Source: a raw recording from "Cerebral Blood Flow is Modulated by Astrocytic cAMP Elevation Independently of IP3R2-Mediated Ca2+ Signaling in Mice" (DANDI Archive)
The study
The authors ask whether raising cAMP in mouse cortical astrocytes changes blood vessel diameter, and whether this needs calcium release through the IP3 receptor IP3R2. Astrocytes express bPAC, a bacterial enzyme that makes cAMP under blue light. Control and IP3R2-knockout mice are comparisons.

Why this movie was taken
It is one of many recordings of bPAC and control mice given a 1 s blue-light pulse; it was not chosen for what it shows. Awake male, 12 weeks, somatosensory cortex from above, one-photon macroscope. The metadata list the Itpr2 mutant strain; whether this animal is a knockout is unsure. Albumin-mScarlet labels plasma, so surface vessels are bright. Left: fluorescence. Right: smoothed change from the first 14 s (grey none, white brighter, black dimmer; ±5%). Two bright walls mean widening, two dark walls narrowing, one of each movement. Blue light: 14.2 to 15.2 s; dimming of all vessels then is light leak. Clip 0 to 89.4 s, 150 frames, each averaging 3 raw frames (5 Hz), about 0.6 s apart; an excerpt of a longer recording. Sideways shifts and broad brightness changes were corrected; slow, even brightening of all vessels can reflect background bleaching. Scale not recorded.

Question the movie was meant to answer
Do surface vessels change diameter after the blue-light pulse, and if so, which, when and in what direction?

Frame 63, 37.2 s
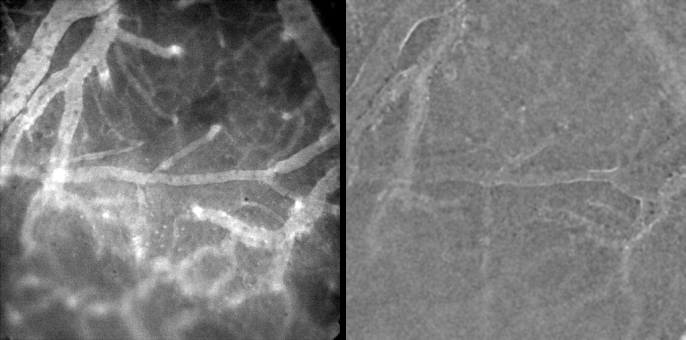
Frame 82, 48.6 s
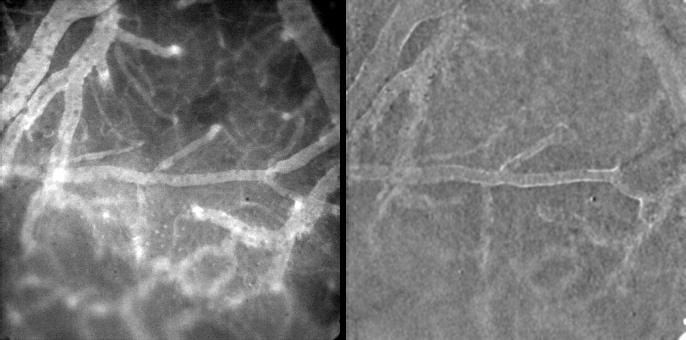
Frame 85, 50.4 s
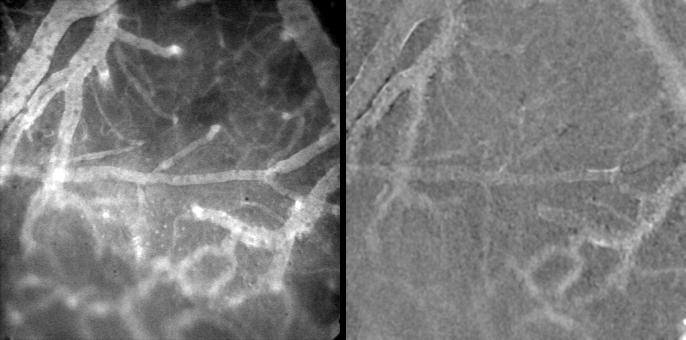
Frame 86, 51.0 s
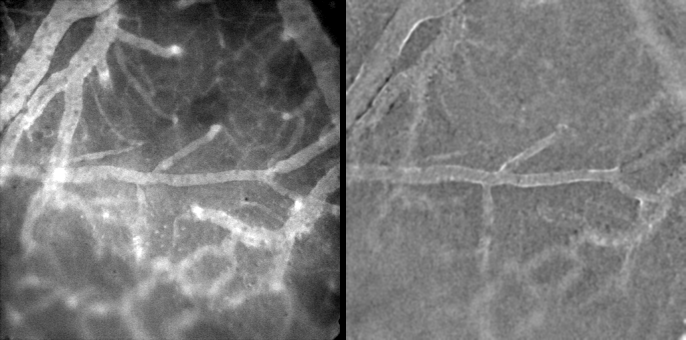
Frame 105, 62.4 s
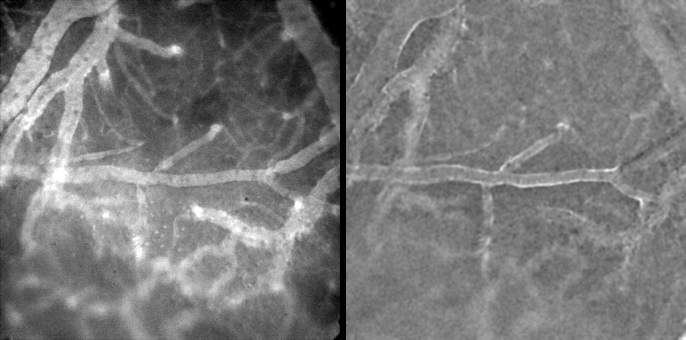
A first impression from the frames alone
The dilated arterial tree repeatedly snaps back to resting calibre, rarely below it, and reopens within a second or two. Seen in frames: at 31.8, 37.2, 39.6, 50.4, 69.0, 78.6, 80.4 and 82.8 s the whole tree loses its paired bright walls together, then regains them. At 50.4 to 51.0 s it reopens in one frame. The troughs stop at or just above the pre-light calibre and do not become constrictions, and the largest trunk only loses part of its widening (about 6 to 4%). Established: arteriolar muscle usually relaxes over a second or more. Inference: relaxed, compliant arteries may be briefly squeezed or depressurised by movement or breathing, or short synchronous constrictor bursts (for example sympathetic) may switch off an ongoing dilator drive. A floor at resting calibre, with smaller swings of the same kind before light, could mean that dilation unmasks a pressure rhythm normally resisted by tone. Sampling at 0.6 s could alias faster rhythms.

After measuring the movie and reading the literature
Widened brain arteries keep narrowing for a second
After a light pulse widened one artery and its branch on the brain surface of an awake mouse by about a fifth, both narrowed together for about a second, 16 times in a minute, without falling below the average width before the light; similar brief but smaller narrowings were already there before the light, and the cause is unknown.

What could not be tested comes first. There is no blood pressure, breathing, nerve or raw-rate signal, and the large dips were not replicated in any of the five other movies. The cause is therefore untested, and the count is one artery with its branch, in one mouse and one trial.

What is seen: after the light pulse this artery widened to about 20% above resting calibre. From 24 to 87 s it narrowed briefly 16 times; in 15 of 16 all four measured segments narrowed together. The median half-width is 1.1 s, and the artery reopened by 12 points in one 0.6 s frame at 50.4-51.0 s.

These are wall movements. Opposite walls move oppositely, a brightness-independent width agrees (r 0.996), and the same detector finds no dips in three neighbouring vessels. Brain displacement, read from a dust speck fixed to the camera, coincides with dips no more than chance (4 of 16, 3.7 expected). Blur rises slightly at dips in one of four segments and fine-vessel sharpness correlates weakly, so a small focus contribution remains possible.

The resting-calibre floor fails as stated: 7 of 16 troughs enter the pre-light range, 9 stop above it, and none falls below the pre-light mean.

The best account is that vasomotor activity already present continues, with larger dips. Rate (2.2 and 2.5 per 10 s) and length (1.12 s) of dips are alike before and after light. Several results strain it. The 0.36 Hz peak does not persist; growth lies partly in a slower band. Swings become one-sided (p 0.001). They shrink as the artery widens further (r -0.47), which also speaks against low tone alone unmasking a pressure rhythm. Upward peaks are as many as dips.

Processing could shape this. Averaging three frames smooths and sets the shortest visible event, so one-frame speed is only an upper bound on duration; it could alias faster rhythms, although breathing would be strongly attenuated. The excerpt leaves 14 s of baseline. Motion and brightness correction would not move two walls oppositely. A view from above cannot separate depth movement.

The nearest opened paper is PMC4188025: nerve-dependent, synchronous, irregular second-scale constrictions in conscious mouse ear arterioles. PMC11023696 shows pial events of similar size and speed. What is left is one case during an astrocyte-cAMP dilation. The source paper could not be opened. More trials at the raw 5 Hz, with blood pressure or a ganglionic blocker, would decide.

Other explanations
1. Squeeze by body movement: FOR, visible brain shifts at 76-84 s amid dips. AGAINST, co-occurrence at chance, 4 of 16 against 3.7 (late epoch 3 of 6 against 3.8), and fast SD without movement frames is still 4.9% (pre 3.4%). About 0.07. 
2. Passive pressure swings unmasked by low tone: FOR, 98% of later windows exceed the pre-light fast SD, and still-frame SD relative to current width is 4.1% against 3.4%. AGAINST, within the dilated period swings shrink as mean width grows (r -0.47). About 0.2. 
3. Brief interruption of the dilation itself (dips as gaps): FOR, negative skew, p 0.001, 0 of 16 below the pre-light mean. AGAINST, 9 of 16 stop above the pre-light range, and dips of the same length and rate precede the light. About 0.12. 
4. Aliased breathing: 0.6 s averaging passes only 10-34% of a 1.2-3 Hz signal, so true swings would have to be several times larger. About 0.05. 
5. Focus or display artefact: disfavoured by opposed walls, second width measure and vessels beside it with 0 dips; art_A blur and fine-vessel sharpness speak mildly for a contribution. About 0.05 as main cause.

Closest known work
NEAREST: PMC4188025 (opened): conscious mouse ear arterioles, vasomotion up to 0.25 /s and brief irregular constrictions, synchronous along the wall, abolished by hexamethonium. Same: awake mouse, second-scale, synchronous and irregular. Differs: ear, no astrocyte dilation. Left as new: one case of such dips during a cAMP-evoked brain dilation, with one-sided swings. 
PMC11023696 (opened): awake mouse pial vessels, spontaneous dilations of 10.4%, 1.6 s half-width, near-instantaneous rise, every 15.8 s. Same: preparation, size and speed. Differs: dilations from rest, not narrowings from a dilated state. 
PMC12361817 (opened): bursts of vasomotion (0.05-0.25 Hz) from arterial walls in the awake mouse brain. Differs: speckle flow measure, slower band. 
PMC5365106 (opened): oscillations at 0.4-0.5 Hz, assigned to Mayer waves, in anaesthetised rats. Differs: species, anaesthesia, retina. 
PMC9481242 (opened): optogenetic pial constriction, rapid, relaxing within 30 s. Differs: imposed, slower recovery. 
PMC10487464 (opened): also AAV albumin-mScarlet through thinned skull; mean diameter and its coefficient of variation unchanged by astrocyte Gq stimulation. Differs: Gq not cAMP, no single-event kinetics.

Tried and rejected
Focus. Sideways motion, by dust tracking and circular shift. Brightness-driven width. Aliased breathing. Floor at resting calibre. Swing growing with dilation. A single unchanged 0.36 Hz rhythm (band power by window). A change in dip rate or length with light. Vein brightening during dips (visible) was weak: r -0.26 to -0.45. Unstable fits not used: rec_16130367 second horizontal segment, rec_16130384 upper and branch segments. Two scripts stopped on formatting errors and were rerun. The earlier count of 17 dips included one at 19.2 s, during the rise; 16 remain from 24 s on.

